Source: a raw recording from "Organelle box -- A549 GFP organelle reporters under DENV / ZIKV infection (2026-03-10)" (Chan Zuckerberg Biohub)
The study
Live human lung adenocarcinoma cells (A549), each well carrying one GFP-tagged organelle marker, were imaged in 3D every 6 h on a spinning-disk confocal, either uninfected (two wells) or after dengue or Zika virus was added.

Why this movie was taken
It is one field of the Zika well D5, one of 16 fields there with this marker; fields may overlap and are not independent replicates. Uninfected (A5, B5) and dengue (C5) wells serve for comparison. Nobody chose it for what it shows, so it may be uneventful. Left: GFP-tagged G3BP1, a marker for stress granules, as the archive's maximum projection, which may not span the cells' whole depth; gamma 0.7, fixed contrast, brightest parts can saturate. Right: label-free phase, one plane, reconstructed from brightfield. Scale 0.353 µm per pixel. Only 4 frames, at 0, 6, 12 and 18 h after the first; filming began a few hours after virus was added, dose not given. No channel reports which cells are infected. Cells can move, divide or detach unseen between frames. No bleaching, drift or focus correction was added.

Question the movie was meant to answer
Does the distribution or brightness of G3BP1, or the shape and number of cells, change over 18 h in a Zika-exposed well, and if so in which cells and when?

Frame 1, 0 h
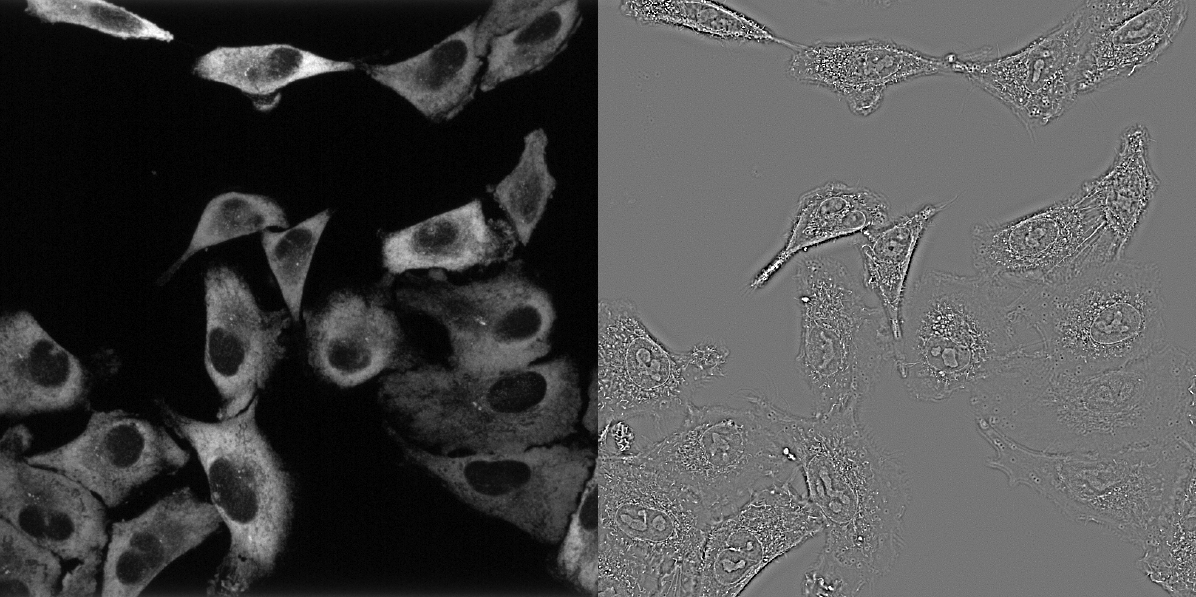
These A549 cells keep G3BP1 ready as a soluble, RNA-binding protein of the cytoplasm. In other work, when stress kinases phosphorylate eIF2α and translation initiation stalls, ribosomes run off their mRNAs. G3BP1 then binds the exposed RNA and condenses with it into stress granules within minutes to an hour. Zika virus could push this either way: its double-stranded RNA can activate the kinase PKR, yet Zika is reported to restrain granule assembly and use G3BP1 for its own replication. The experiment asks which, if either, appears here over 18 h.

At this first time point, hours after virus addition, the cells are not in an overt stress-granule response. G3BP1 fills the cytoplasm diffusely and is largely excluded from the nuclei. A few cells carry sparse, faint specks, some near the nucleus, which could be small G3BP1 assemblies or autofluorescent vesicles. G3BP1 signal differs between neighbours, probably reflecting expression and cell thickness, since broad, flat cells look dimmer than compact ones.

Phase shows roughly twenty mostly well-attached cells, spread or spindle-shaped, with distinct nucleoli and open space to migrate into. Nothing here identifies infected cells; even diffuse G3BP1 fits uninfected, early-infected or granule-suppressed cells alike.

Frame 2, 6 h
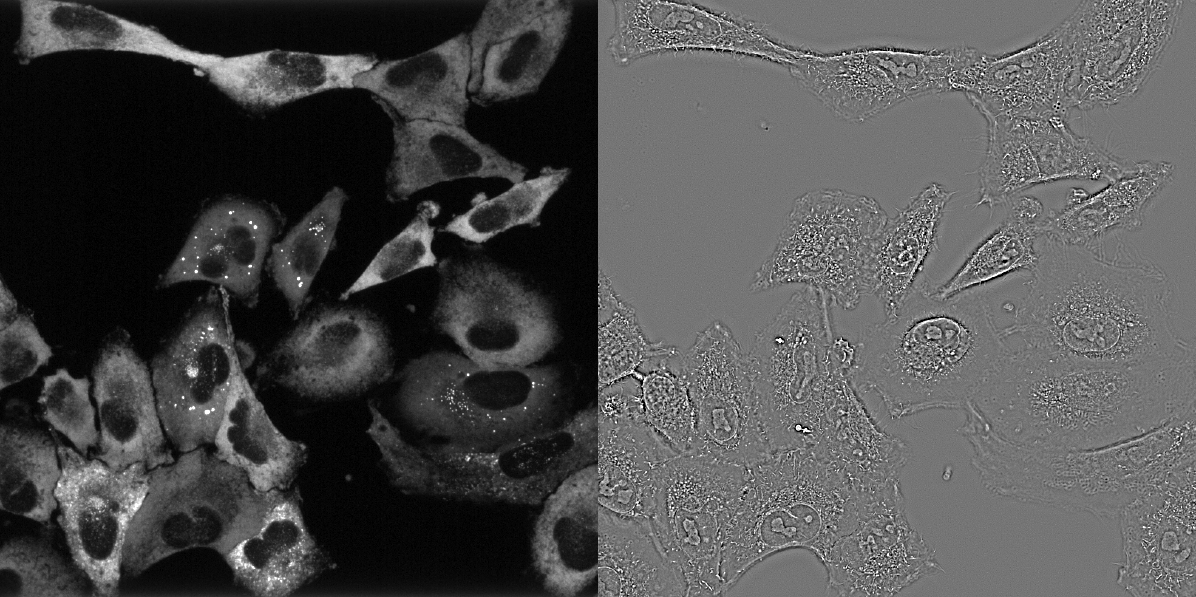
Several of these cells have now condensed G3BP1 into bright foci, while most of their neighbours keep it diffuse. In at least four cells, including the adjacent pair mid-field and a large flat cell, discrete foci sit in cytoplasm that has turned smooth and is dimmer than in many neighbours. Soluble G3BP1 may have been drawn in, but the flat cell was already dim before. Foci seen over nuclei probably lie above or below them in the projection.

Uninfected fields filmed alongside show no such foci, and the cell-by-cell pattern fits uneven infection, perhaps with PKR stalling translation in some cells. Infection is unmarked, and stress granules are not the only candidate: in A549 cells, RNase L activated by double-stranded RNA makes small, round G3BP1 bodies without PKR (PMC7008361). Some responders also gather fine specks beside the nucleus, possibly G3BP1 near viral replication membranes. Two cells at the lower edge differ: their cytoplasm is bright and finely speckled, perhaps an earlier or separate state.

Responders remain spread and attached in phase, so G3BP1 has reorganised without obvious cell death. The six-hour gap hides when assembly began.

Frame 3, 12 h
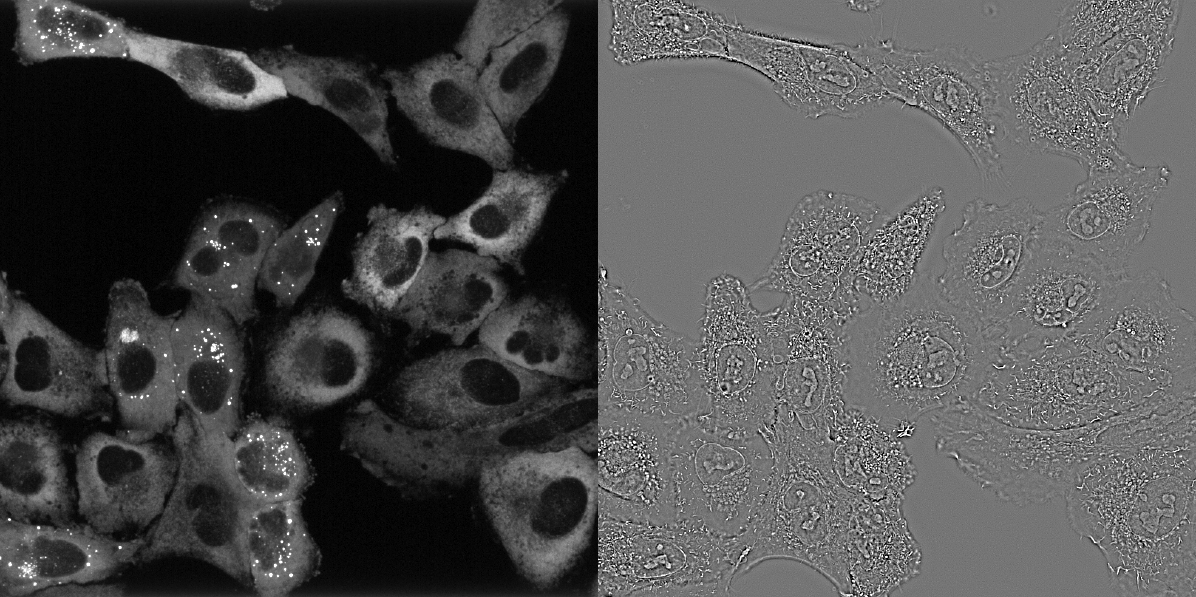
G3BP1 condensation has spread to more cells, but it also proves reversible. About eight cells now hold discrete foci, including the end cell of the upper chain, which was diffuse at 6 h, and a left-of-centre cell with one large cluster beside its nucleus. The mid-field pair still has foci, with the fine specks beside the nucleus now coarser clusters, as if small assemblies had fused or grown.

The large flat responder on the right has lost its foci and its G3BP1 is diffuse and grainy again; the cell below it has also lost its specks. If the foci were stress granules, translation may have restarted there, or assembly is being suppressed. In interferon-treated cells with hepatitis C virus, opposing eIF2α phosphorylation and GADD34 activity makes granules cycle (PMC4996823); six-hour sampling cannot show whether that happens here.

One finely speckled lower-edge cell now appears to carry discrete foci, so speckling may precede coalescence, though movement makes identities uncertain. Its granule-bearing neighbour looks more compact with a ruffled edge, perhaps retracting. Most others remain spread, and cell number is broadly unchanged.

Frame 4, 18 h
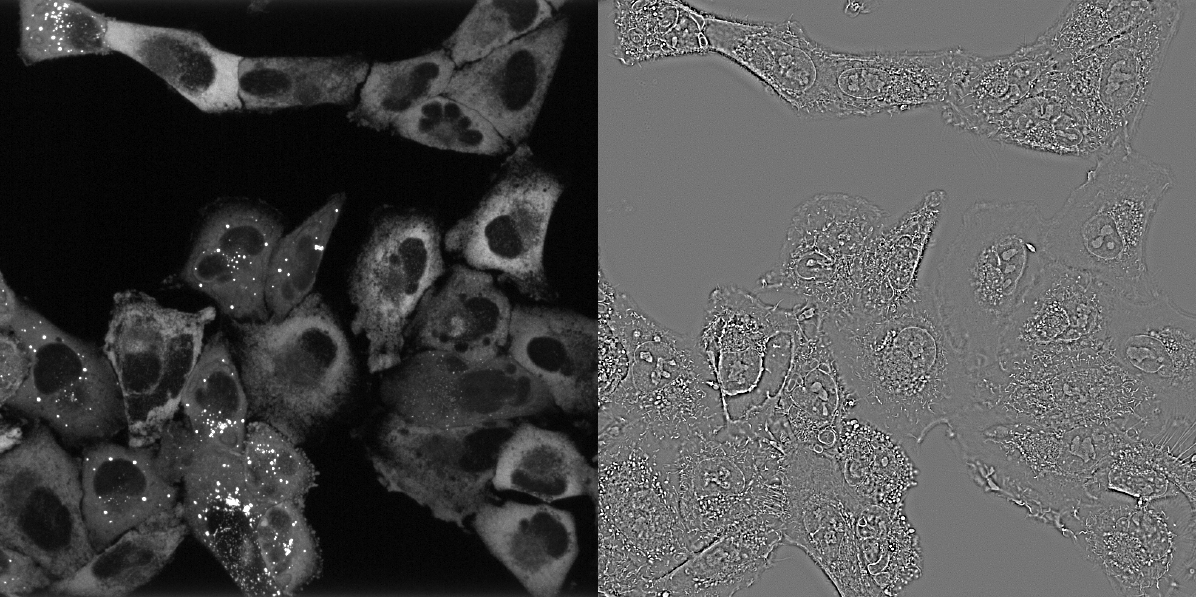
G3BP1 condensation is still spreading cell by cell. The large cell beside the granule-bearing lower-edge pair, diffuse at 12 h, now packs G3BP1 into coarse clusters capping one side of its nucleus, with finer bodies strewn through a zone otherwise poor in G3BP1. Two left-side cells have also gained scattered foci. The mid-field pair keeps its foci, so either stress persists or foci re-formed between frames. Fine specks have returned in what is probably the large flat cell on the right, compatible with cycling but not proof of it.

One left-of-centre cell that had foci and a juxtanuclear cluster has lost both. It still covers roughly its former ground, but a large, smooth, G3BP1-poor compartment with sharp phase edges now wraps its nucleus and squeezes the remaining G3BP1 into a patchy rim. This probably is a giant vacuole and a failing cell; Zika can drive ER-derived vacuolation and a paraptosis-like death (PMC6971992). Retraction or tearing could look similar.

Two compact granule-free cells replace one large cell at lower right, and another pair appears in the upper chain, suggesting unseen divisions. Several nuclei are lobed, but uninfected A549 cells filmed alongside have similarly lobed nuclei, so lobing does not mark infection here. Lack of granules does not prove a cell uninfected either.

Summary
G3BP1 is a soluble cytoplasmic protein that condenses with untranslated mRNA into stress granules when translation initiation stalls, and disperses when it resumes. In this Zika-exposed field it moved between diffuse and condensed states cell by cell. At 0 h G3BP1 was essentially diffuse, with only faint specks. By 6 h at least four cells held bright foci in smooth cytoplasm. By 12 h about eight cells had foci, including the end cell of the upper chain, while the large flat responder on the right had returned to diffuse. At 18 h more left-side and lower cells had foci, one with coarse clusters capping its nucleus, and fine specks reappeared in probably the same flat cell. The mid-field pair had foci from 6 h onward. Most cells stayed attached; one former responder lost its foci and probably formed a giant vacuole by 18 h. Three uninfected fields showed no comparable foci, whereas another Zika field and a dengue field gained them by 12 h, so the response goes with virus but is not unique to Zika. PKR signalling is a plausible cause: in A549 cells Zika triggers PKR-dependent eIF2α phosphorylation, mostly after 12 h of infection, yet one study found no translation arrest (PMC10653888). Neither infection nor translation was measured here.

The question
The movie answers partly. G3BP1 distribution clearly changes: it is diffuse at 0 h, forms foci in a minority of cells at 6 h, and does so in more cells at 12 and 18 h, with loss in some. Mean G3BP1 brightness per cell area falls by about a sixth over 18 h, but uninfected fields fall by roughly 7 to 16%, so spreading or bleaching may explain most of it; a saturating maximum projection cannot settle abundance. Cell number rises modestly, probably through unseen divisions and movement into the field. Most cells keep their shape, apart from the hollowed cell at 18 h. Nuclear lobing is no guide, since uninfected cells show it as strongly. The control fields support a link to virus exposure, but they are few and come from single wells. Which cells are infected remains unanswered without an infection marker.

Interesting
1. Granule-bearing cells often adjoin one another, as in the mid-field and lower-edge pairs. Sisters might share infection or stress sensitivity, or signals might act locally: factors released by calicivirus-infected cells induce G3BP1 granules in uninfected neighbours (PMC8976915). Confidence is low in so few cells. Lineage tracking, a Zika reporter and neighbour statistics would test this.

2. The foci may not all be stress granules. Many are small and round, like the RNase L-dependent bodies A549 cells form when sensing double-stranded RNA (PMC7008361); the coarse clusters at 18 h look more like stress granules. Loss in the flat cell at 12 h is fairly certain; cycling is not. TIA-1 staining, which marks stress granules but not RNase L bodies, imaging every few minutes, and loss of PKR, RNase L or GADD34 would separate these.

3. The former responder at 18 h has a smooth, G3BP1-poor compartment around its nucleus, and similarly hollowed cells appear in another Zika field. Zika-driven ER vacuolation is a good candidate (PMC6971992), and loss of foci there may mean failure of the cell rather than recovery. With one clear case here, confidence is moderate. An ER marker, viral NS3 staining and a membrane-integrity dye would test it.

